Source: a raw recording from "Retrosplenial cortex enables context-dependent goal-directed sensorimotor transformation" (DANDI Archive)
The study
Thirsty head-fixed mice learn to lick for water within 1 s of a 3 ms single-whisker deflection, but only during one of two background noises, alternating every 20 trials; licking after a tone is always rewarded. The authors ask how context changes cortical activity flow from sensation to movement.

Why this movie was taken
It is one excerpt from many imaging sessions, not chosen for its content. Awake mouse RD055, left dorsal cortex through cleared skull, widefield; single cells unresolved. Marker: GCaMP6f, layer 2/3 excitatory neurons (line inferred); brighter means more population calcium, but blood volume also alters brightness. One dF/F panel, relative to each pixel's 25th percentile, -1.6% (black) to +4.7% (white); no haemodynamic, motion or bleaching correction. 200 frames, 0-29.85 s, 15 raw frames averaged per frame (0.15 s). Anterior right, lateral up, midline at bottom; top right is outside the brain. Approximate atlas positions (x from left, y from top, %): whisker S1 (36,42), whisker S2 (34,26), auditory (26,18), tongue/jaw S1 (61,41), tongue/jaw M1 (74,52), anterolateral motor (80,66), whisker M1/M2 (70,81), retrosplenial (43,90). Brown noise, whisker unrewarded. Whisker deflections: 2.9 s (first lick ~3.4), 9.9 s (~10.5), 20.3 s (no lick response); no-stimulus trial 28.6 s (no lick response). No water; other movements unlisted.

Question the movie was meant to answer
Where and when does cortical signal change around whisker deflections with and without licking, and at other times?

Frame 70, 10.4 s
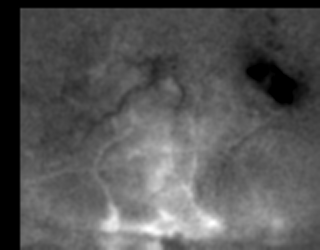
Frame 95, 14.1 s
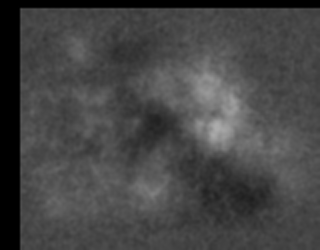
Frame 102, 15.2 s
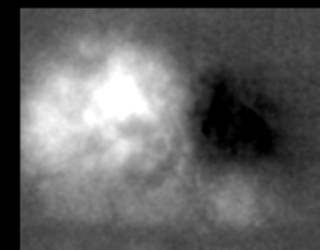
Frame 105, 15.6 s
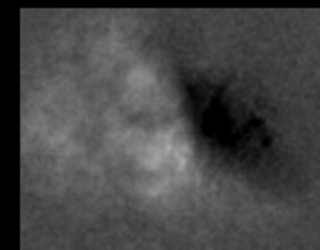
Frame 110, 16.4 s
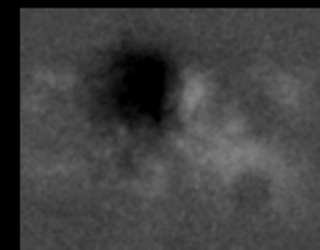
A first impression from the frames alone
Whisker cortex bursts about every 2.4 s across five events (12.8, 15.2, 17.6, 20.1, 22.4 s). Seen in frames and recorded in the notes: S1-S2 rises at 12.8, 15.2, 17.6, 20.1 and 22.4 s, so the intervals are about 2.4, 2.4, 2.5 and 2.3 s. Only the fourth event lies near a listed deflection (20.3 s), and it peaks before that deflection. The second touch response (10.1 s) comes 2.7 s before the first event, so touch or licking might have set the phase. The notes treat each event as a separate bout. Established: breathing and whisking cycles are faster than this and classical vasomotion is slower. Inference: this could be an infraslow excitability or arousal rhythm, or regularly spaced whisking bouts. The third deflection may have gone unseen because it fell just after a peak. The bursts differ in size and accompanying areas. The run breaks after 22.4 s (S1 is dark near 24.6 s; the next flare is at 26.3 s), and the events were picked by eye, so chance regularity is possible.

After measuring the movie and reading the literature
Five evenly spaced touch-cortex flares, perhaps a coincidence
In one of six clips, for about ten seconds, the whisker-touch cortex of an awake mouse flared five times roughly 2.4 seconds apart; the evenness depends on which flares are counted and was not seen before or after, so it is more likely chance spacing of ordinary spontaneous activity than a rhythm, but this clip cannot settle it.

What could not be tested comes first: the deciding checks (whole session, haemodynamic correction, whisker and pupil video) are not available, so the cause of the spacing is unseen.

In one clip of one mouse, all five named flares exist. Whisker S1-S2 signal peaks at 12.60, 15.15, 17.55, 20.10 and 22.35 s, 2.25-2.55 s apart. The large ones rise within one or two frames over broad areas rather than vessels, faster than blood volume usually changes (established knowledge), so calcium is their likely source. The 15.15 s flare is clipped by the display, so its size is a lower limit.

Whether the evenness means anything is undecided. Against it: the flares differ in size and shape, and the first one's map barely resembles the others. The weakest, at 17.55 s, has a near-equal twin at 18.3 s, and an unnamed peak at 19.65 s is higher than it. The run appears only over a narrow range of detection thresholds. Four similar peaks outside it are uneven, and no slow cycle exceeds random traces before or after (p 0.17-0.68). Autocorrelation at 2.4 s is unremarkable (p 0.36).

For it: the spectrum peaks at 0.406 Hz, p 0.002, 0.027 or 0.06 as the noise model becomes richer. Five-flare regularity, searched over thresholds, gives p 0.035-0.052, and 0.005 against a refractory random process. None of these counts the reader's freedom to choose area, run and clip.

The run repeats in none of five other clips, but that absence is weak: an implanted five-pulse train was clearly recovered in only two of five, the simple spectral test is lenient, and the stricter ones miss a strong implanted sine in four of five. The dye control also shows slow power at 0.37 Hz, so blood or movement may contribute to slow parts. A 30 s excerpt makes a chance run of five easy; baseline subtraction and frame averaging are unlikely to have produced it.

Neither of the two earlier touches starts an even train, which argues against touch setting the phase. The third touch came after S1 had peaked and shows no added step; masking is possible but untested.

I favour chance spacing of ordinary spontaneous activity (about 60%), then self-paced movement (22%), then an intrinsic slow rhythm (12%). The nearest paper opened describes spontaneous barrel-cortex calcium motifs in awake mice; movement-driven fluctuations are also known, and 0.4 Hz rhythms tied to events in rats are a distant parallel. The source passages read report no such spacing. What would be new is only the even spacing, and it is unproven.

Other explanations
Transient behavioural pacing (whisking, fidgets or unrewarded licks spaced about 2.4 s). Probability 0.22. For: whisker motor cortex peaks at 12.9, 15.3, 17.55, 20.55, 22.35 s; movements are established drivers of cortical fluctuation. The deciding test, whisker/jaw/pupil video, cannot be run here.

Intrinsic slow excitability or arousal rhythm near 0.4 Hz. Probability 0.12. For: spectral peak in S1, S2 and wM. Against: no excess before or after; global trace p 0.11. Needs the full session; cannot be run here.

Phase set by the 9.9 s touch. Probability 0.02. Against: 0 of 2 earlier touches is followed at once by an even train; after 2.9 s the next peaks are 4.8 and 7.65 s. After 9.9 s S1-S2 only climbs from a trough to about 0.4%.

Blood, motion or processing alone. Probability 0.04. Against for the large events: rises within one or two frames (S1 1.2 to at least 4.7% in 0.15 s) and areal rather than vessel-shaped maps. Not excluded for slow parts: GFP has a 0.37 Hz peak, the corner outside the brain correlates 0.29 with S1-S2, and no motion registration or haemodynamic regression was possible. Averaging 15 frames (100 Hz to 6.67 Hz) could alias heartbeat or fast breathing to 0.4 Hz, but the averaging strongly suppresses those rates, so not to several percent (inference). Baseline subtraction is a constant per pixel and cannot create timing. Excerpting to 30 s can: a stretch of only five cycles makes chance evenness easy.

Masked third touch: S1 peaks at 3.72% at 20.10 s, before the 20.3 s deflection, then 3.17, 3.07, 2.16%. No added step is visible in 1 of 1 case; masking versus a weak response cannot be separated at 0.15 s.

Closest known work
Nearest: PMC5328594 (opened, passages): spontaneous mesoscale GCaMP motifs in awake mice, and a caption (Figure 1-figure supplement 1) for the spectrum of resting barrel-cortex GCaMP and reflectance; figure not seen. Same: unprompted barrel-cortex calcium activity. Differs: no 2.4 s spacing in the passages read. Left as new: only the even spacing, in one run of one clip, which is unproven.

PMC8802326 (opened, passages): whisking and fidgets drive spontaneous neural and haemodynamic signals. Same: a likely cause. Differs: no fixed interval found.

PMC10070758 (opened, passages): about 0.4 Hz LFP cycles in awake rat prefrontal cortex and hippocampus, phase-locked to task events, with uneven cycle lengths. Same: frequency. Differs: species, areas, signal, task.

PMC13326863 (opened, passages): spontaneous whisking events and auditory cortex. Differs: no regular interval found.

PMC7758730 (abstract only): widefield cortical state fluctuations during tasks.

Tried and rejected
Could not be run: full-session spectrum, haemodynamic correction, whisker/pupil/respiration alignment, motion registration. Run: ROI sizes; AR1-3 surrogates for spectrum, slow-cycle amplitude and threshold-scanned regularity; AR1 for autocorrelation; interval reordering; refractory random process; sinusoid fits in and outside the run; event-map correlations; duplicate, ceiling and corner checks; injected sine and five-pulse controls. Rejected on checking: my earlier use of AR2/AR3 spectra as evidence that the rhythm is absent from other clips, because those tests miss an injected sine in 4 of 5.

